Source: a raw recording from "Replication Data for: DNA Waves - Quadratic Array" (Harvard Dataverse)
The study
Cell-free polymer physics, with no cells or enzymes. Solutions of purified, fluorescently stained DNA are driven by pressure through a square array of fixed micropillars and filmed. DNA length (1 to about 166 kbp), concentration, buffer and pressure vary between recordings.

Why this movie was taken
It is one condition in that collection, and one of several pressures (25 to 500 mbar) listed for the same sample: 5 kbp DNA, 422 ng/uL, 5x TE with beta-mercaptoethanol (inferred 3%). Nominal pressure here is 500 mbar; when it was switched on or off is unknown. Single panel, widefield fluorescence, 10x, mid-array (inferred). Grey is DNA-bound dye (YOYO-1 per the paper); brightness roughly follows local DNA amount and illumination. Pillars (about 18 um pitch) and walls are dark. About 1.60 um/pixel (inferred). 225 consecutive raw frames, 101.7 ms apart, 100 ms exposure, 18.52 to 41.31 s of a 60 s recording. Contrast is fixed for this movie (gamma 0.8) and not comparable between movies. Flow direction along the channel is not recorded, fluid can pass several pillars between frames, and single molecules are not resolved. Not chosen for its content; it may be uneventful.

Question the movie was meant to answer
Under this condition, does the DNA fluorescence between the pillars stay uniform and steady, or does it vary in space or time, and if so how?

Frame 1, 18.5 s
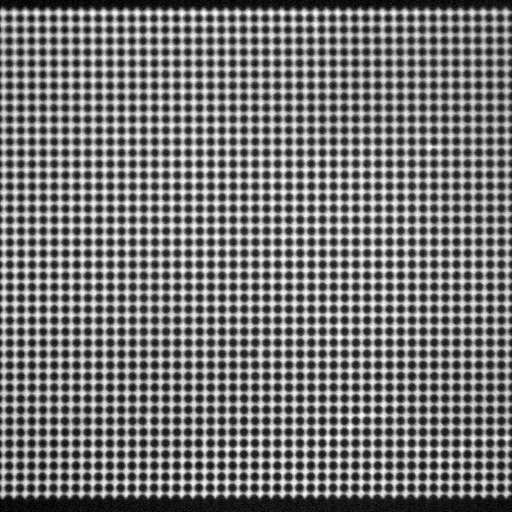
The system is a solution of purified 5 kbp DNA pushed through a square forest of fixed micropillars, with no cells or enzymes. Each molecule is about 1.7 µm long when extended but coils to a few tenths of a micrometre, so it is far smaller than the gaps. At 422 ng/µL I estimate that the coils just overlap, at roughly one to three times the overlap concentration, with a relaxation time of perhaps milliseconds to tens of milliseconds. Fluid squeezing between pillars stretches and shears the coils. If they cannot relax before the next pillar, elastic stress can build up and destabilise the flow; longer DNA in such arrays is known to gather into concentration bands or waves. The experiment asks whether short DNA does this at 500 mbar, the highest pressure listed.

At 18.5 s the DNA fills every space between pillars, and the close-up shows no sharp bands, depleted zones or accumulation on one side of the pillars. It is not perfectly even across the channel: fluorescence falls by about 10% from mid-channel toward one side wall, which could be uneven light or a real cross-channel difference in DNA. The dimmer narrow gaps probably reflect optical blur from neighbouring pillars, and a few faintly brighter spots are too weak to interpret. One frame cannot show whether or how fast the solution is flowing.

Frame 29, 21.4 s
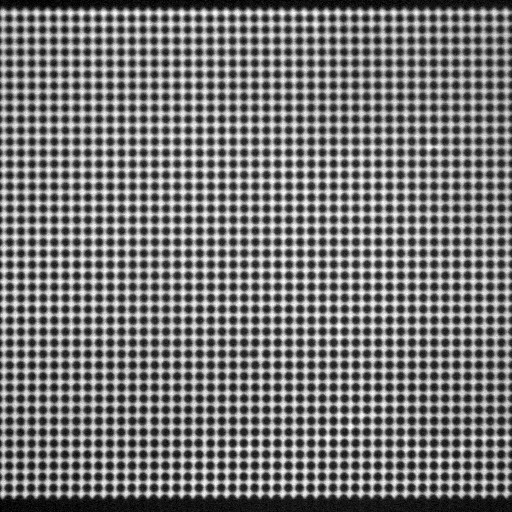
The DNA is slowly rearranging across the channel over these 2.9 s, although no sharp band, depleted patch or wave passes through. Lanes several pillars wide, running parallel to the side walls along the whole view, gain or lose DNA signal by about half a percent. The edge of the DNA-richer mid-channel fluid shifts by about one pillar row toward one side wall, the lane it enters brightens, and a lane near the opposite wall dims. These changes are far too faint to see against noise in a single gap, but appear when the signal is averaged along each lane.

Because each lane changes together along its length, this is more like a supply of slightly richer and poorer fluid being drawn through the array than a wave forming around pillars. Why the streams shift sideways cannot be told from here: the inlet supply may be uneven, or the flow may be redistributing. Large concentration waves that outlast the exposure are still absent, and weak or faster fluctuations would be averaged out over each 100 ms.

A few faintly brighter spots remain in the same gaps. They are not drifting with the fluid, and may be stuck DNA or small device defects.

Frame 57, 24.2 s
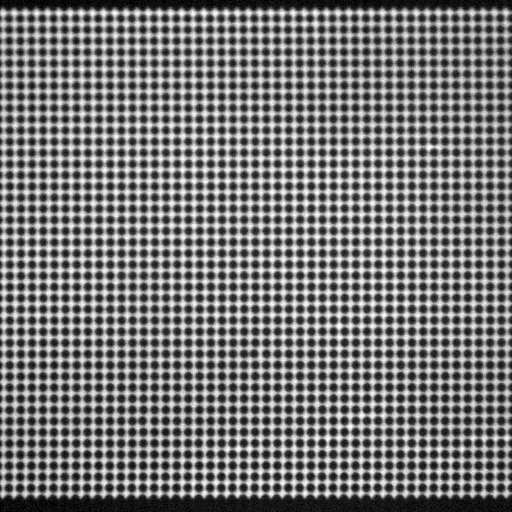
The DNA lanes keep shifting for another 2.8 s. The edge of the richer mid-channel fluid advances by about one more pillar row toward the same side wall, so it is moving sideways at roughly 6 µm/s, and the lane near the opposite wall keeps losing signal. Each lane still changes by only about half a percent, smoothly and along its whole length. No dense wave or front crosses the view, so this slow lateral drift is the main departure from uniformity, and brief fluctuations within an exposure remain hidden.

The clearest of the fixed bright spots stays in the same gap throughout and looks slightly drawn out parallel to the channel walls. A small DNA aggregate caught on a pillar and trailing along the flow could look like this. The same gap is only about 4% brighter than its neighbours in the 25 mbar recording of this sample but about 14% brighter here, which favours caught material over a fixed flaw in the device. It shows no clear growth within this interval, and the DNA around it shows no enriched or depleted wake.

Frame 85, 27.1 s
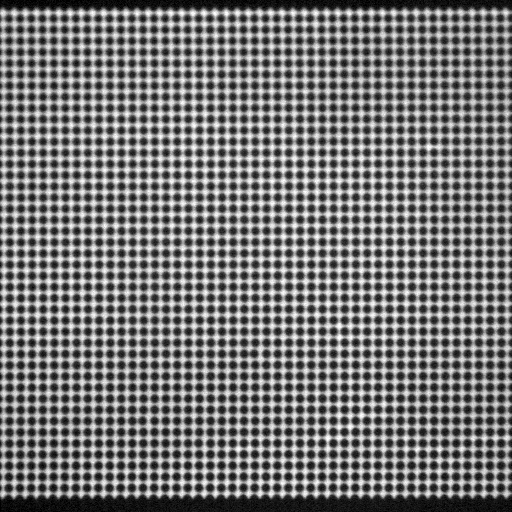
The DNA keeps redistributing between lanes over these 2.9 s. The richer mid-channel fluid moves about one more pillar row toward the same side wall, the lane it enters gains about 0.7%, and mid-channel itself now begins to lose signal, by about 0.5%. A broad change of supply would brighten or dim the whole width together; gains in some lanes and losses in others suggest that streams of slightly different DNA content are moving sideways or being exchanged.

The fluorescence averaged over the whole channel has meanwhile held for about 8.6 s, within about 0.4%. Either the dye bleaches little under this illumination, or flow keeps replacing exposed DNA with fresh solution. The clearest fixed bright spot also remains in its gap without obvious growth or a wake. The longer record still argues against strong concentration waves, but not against slow, weak reorganisation.

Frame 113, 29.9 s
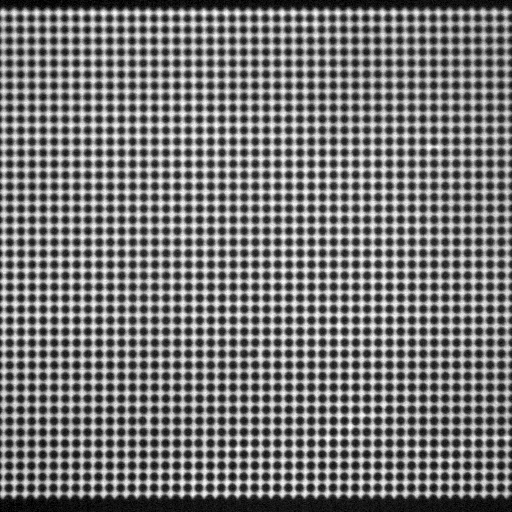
The solution is flowing, and one object now shows how fast. At 29.0 to 29.3 s a faint bright streak runs along a single lane between two pillar rows, crossing the view in four successive frames from the slightly dimmer end toward the other. It advances about 250 µm per frame, or roughly 2.4 mm/s, passing 13 or 14 pillars in each exposure. It is probably a small clump of DNA or other bright particle carried by the fluid, so this is the speed in one lane rather than the mean for the channel.

At that speed the fluid in view is replaced about three times a second. The DNA lanes shift far more slowly: during these 2.8 s the lane filling toward one side wall gains about another 0.8%, mid-channel loses about 0.5%, and the lane near the opposite wall keeps dimming. The lanes are therefore not lingering patches of DNA but streams continually fed from upstream.

Diffusion would hardly blur them. I estimate that a 5 kbp coil needs tens of seconds or more to diffuse one pillar spacing, and it crosses the view in about a third of a second. Neighbouring streams that enter with slightly different DNA content would stay distinct, which makes uneven supply a simple explanation, though flow that sorts or steers DNA upstream is not excluded.

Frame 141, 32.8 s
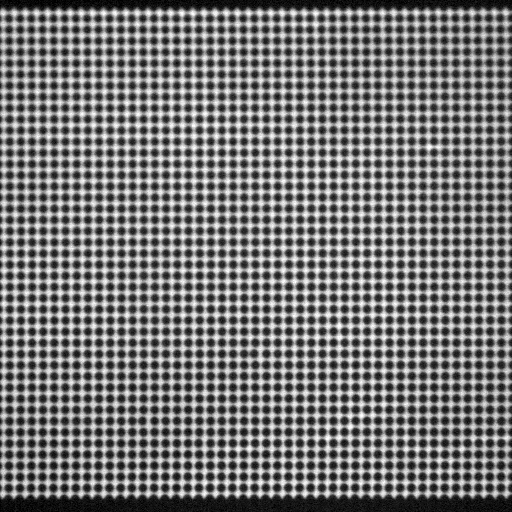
The DNA streams go on rearranging over these 2.9 s. The lane filling toward one side wall gains about another 0.7%, a second lane on the other side of mid-channel also gains slightly, and mid-channel and the lane near the opposite wall lose a little more. No sharp depleted zone or travelling wave appears, and the clearest bright spot remains in its gap.

The solution is also not equally rich from wall to wall: fluorescence toward one side wall is about 10% below mid-channel. In the other recordings of this sample the cross-channel profile has a different shape at each pressure, so light alone cannot explain it and part is probably DNA content. In other sheared polymer solutions, stretched coils can drift away from walls and leave a depleted layer. The pattern here is lopsided and tens of pillars wide, so it fits uneven streams better than such a layer, which could still be too thin to resolve.

One end of the view is slightly dimmer, but this shading along the channel is the same at every pressure, so it is more likely uneven illumination than a DNA gradient.

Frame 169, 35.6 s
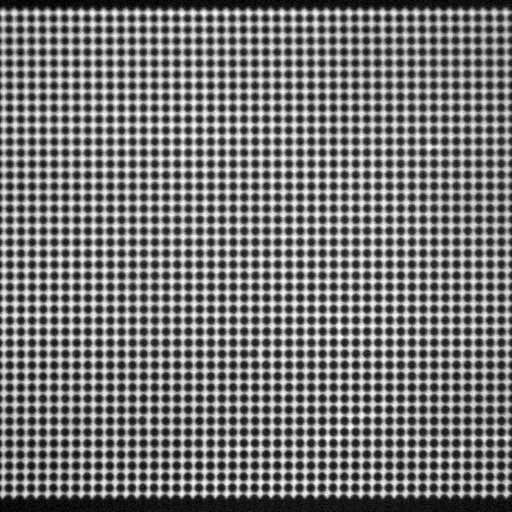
The DNA streams keep shifting in the same sense over these 2.8 s. The lane toward one side wall gains about another 0.6%, while mid-channel and the lane near the opposite wall each lose a few tenths of a percent. No travelling wave or sharply depleted zone forms, and the clearest bright spot remains in its gap.

The DNA shows no sign of building up on the pillars: they stay dark, without bright rims, and no additional gaps have become bright or blocked. Visible fouling is therefore confined to the few fixed spots. Short coils probably slip past the posts, whereas much longer molecules are known to hook around posts in other arrays. Because solution was seen to stream through the array a few seconds earlier, this absence of build-up probably describes flowing rather than still DNA, although a thin adsorbed layer would be hidden by blur and by the bright solution.

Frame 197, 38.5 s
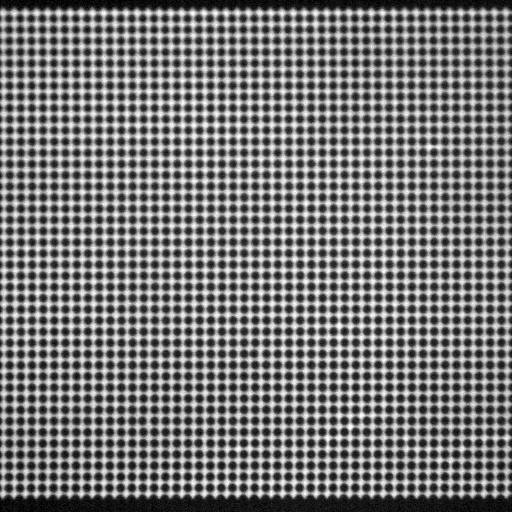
The redistribution of DNA between streams is slowing. Over these 2.9 s the lane toward one side wall gains only about 0.35%, roughly half its earlier pace, and mid-channel loses little more. The lane near the opposite wall still dims by about 0.3%. No travelling wave or sharply depleted zone appears, and the clearest bright spot stays in its gap.

A rough comparison of timescales shows that weak elasticity cannot simply be assumed. At the roughly 2.4 mm/s of the bright object that passed at 29 s, fluid meets a new pillar every 7 to 8 ms. That lies within the few to tens of milliseconds I estimated for relaxation, so coils may not fully recover between pillars. Stretching alone is evidently not enough to produce strong waves here. The coils' small size may matter as well: in related work, DNA shorter than the spacing between pillar rows formed no waves (PMC10893274), and 5 kbp DNA is about ten times shorter than this pitch.

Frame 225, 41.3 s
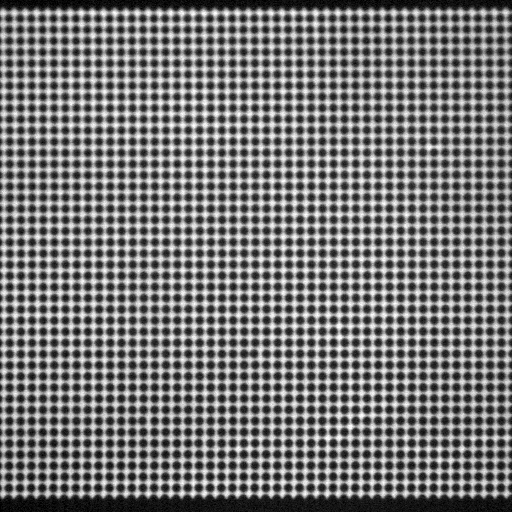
The DNA streams have nearly settled in these last 2.8 s. The lane toward one side wall gains only about another 0.2%, and mid-channel hardly changes. No travelling wave or depleted zone appears, and the clearest bright spot remains in its gap without growing or leaving a wake.

Over the full 22.8 s, the DNA fluorescence is nearly uniform but not steady. The edge of the richer mid-channel fluid has moved about five pillar rows, roughly 90 µm, toward one side wall. The lane it entered has gained about 4.6%, mid-channel has lost about 1.5%, and a lane near the opposite wall has lost about 2.7%, while the mean over the channel rose by only about 0.4%. Since fluid crosses the view in a fraction of a second, these slow changes probably reflect streams fed from upstream rather than waves made by the pillars in view. That 5 kbp coils form no strong waves here fits their being much shorter than the pillar spacing, but fluctuations that are weak or faster than an exposure would be missed. Tracer beads could map the flow and show whether it shifts with the lanes, and longer DNA at the same pressure would test the role of coil length.

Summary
The system is a cell-free solution of stained 5 kbp DNA driven through a square forest of fixed pillars. The coils are sheared and stretched in each gap and may relax before the next pillar. If stress accumulates faster than it relaxes, flow can become unstable; longer DNA in such arrays is known to gather into bands or waves.

Here the DNA formed no strong waves, sharp depleted zones or build-up on pillars, but it was slowly rearranging. Lanes several pillars wide, parallel to the walls and running the length of the view, changed by about 2 to 5% between 18.5 and 41.3 s. The edge of the richer mid-channel fluid moved about 90 µm toward one side wall, and a lane near the opposite wall dimmed. The solution was flowing: a bright object crossed in four frames at about 29 s, at roughly 2.4 mm/s in its lane. The lanes are therefore probably streams fed from upstream. At that speed a coil meets a pillar every 7 to 8 ms, within my estimate for relaxation (milliseconds to tens of milliseconds), so quick relaxation alone may not explain the absence of waves. In related work, DNA shorter than the spacing between pillar rows formed none (PMC10893274).

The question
The DNA fluorescence between the pillars is nearly uniform but not steady. It varies weakly across the channel and slowly in time, in lanes parallel to the walls. One lane gained about 4.6%, mid-channel lost about 1.5%, and a lane near the opposite wall lost about 2.7%, while the channel mean changed by about 0.4%. The change is fastest before about 35 s and has nearly settled by 41.3 s. The fixed dimming toward one end of the channel is probably illumination, since it is the same at other pressures; the cross-channel profile is not, so part of that is probably DNA.

The movie answers the question well for slow changes and for strong waves, which are absent. It answers only partly for weak fluctuations faster than the 100 ms exposure. It does not show what moves the lanes, or whether the flow itself is stable.

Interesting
1. The lanes drift sideways at only a few micrometres per second while fluid streams past hundreds of times faster. I am confident of the drift, which agrees in all three thirds of the view and has no counterpart in the 25 mbar recording. Uneven supply from the inlet is the simplest cause; elastic steering of the flow is another. Imaging the inlet at the same time, or a second dye in well-mixed buffer, would separate these.

2. One bright object revealed the flow, its direction along the channel (from the slightly dimmer end) and a speed of roughly 2.4 mm/s. I am confident something passed, but not what it was, and one lane does not give the mean speed. Tracer beads with shorter exposures would give both.

3. The clearest bright spot, slightly drawn out parallel to the walls, stays in one gap without growth. It is about 14% brighter than its neighbours here but only about 4% at 25 mbar, so caught material, perhaps DNA, is more likely than a fixed device flaw. I am sure it is stationary, but not what it is. DNase treatment, or imaging the chip before loading DNA, would test this.

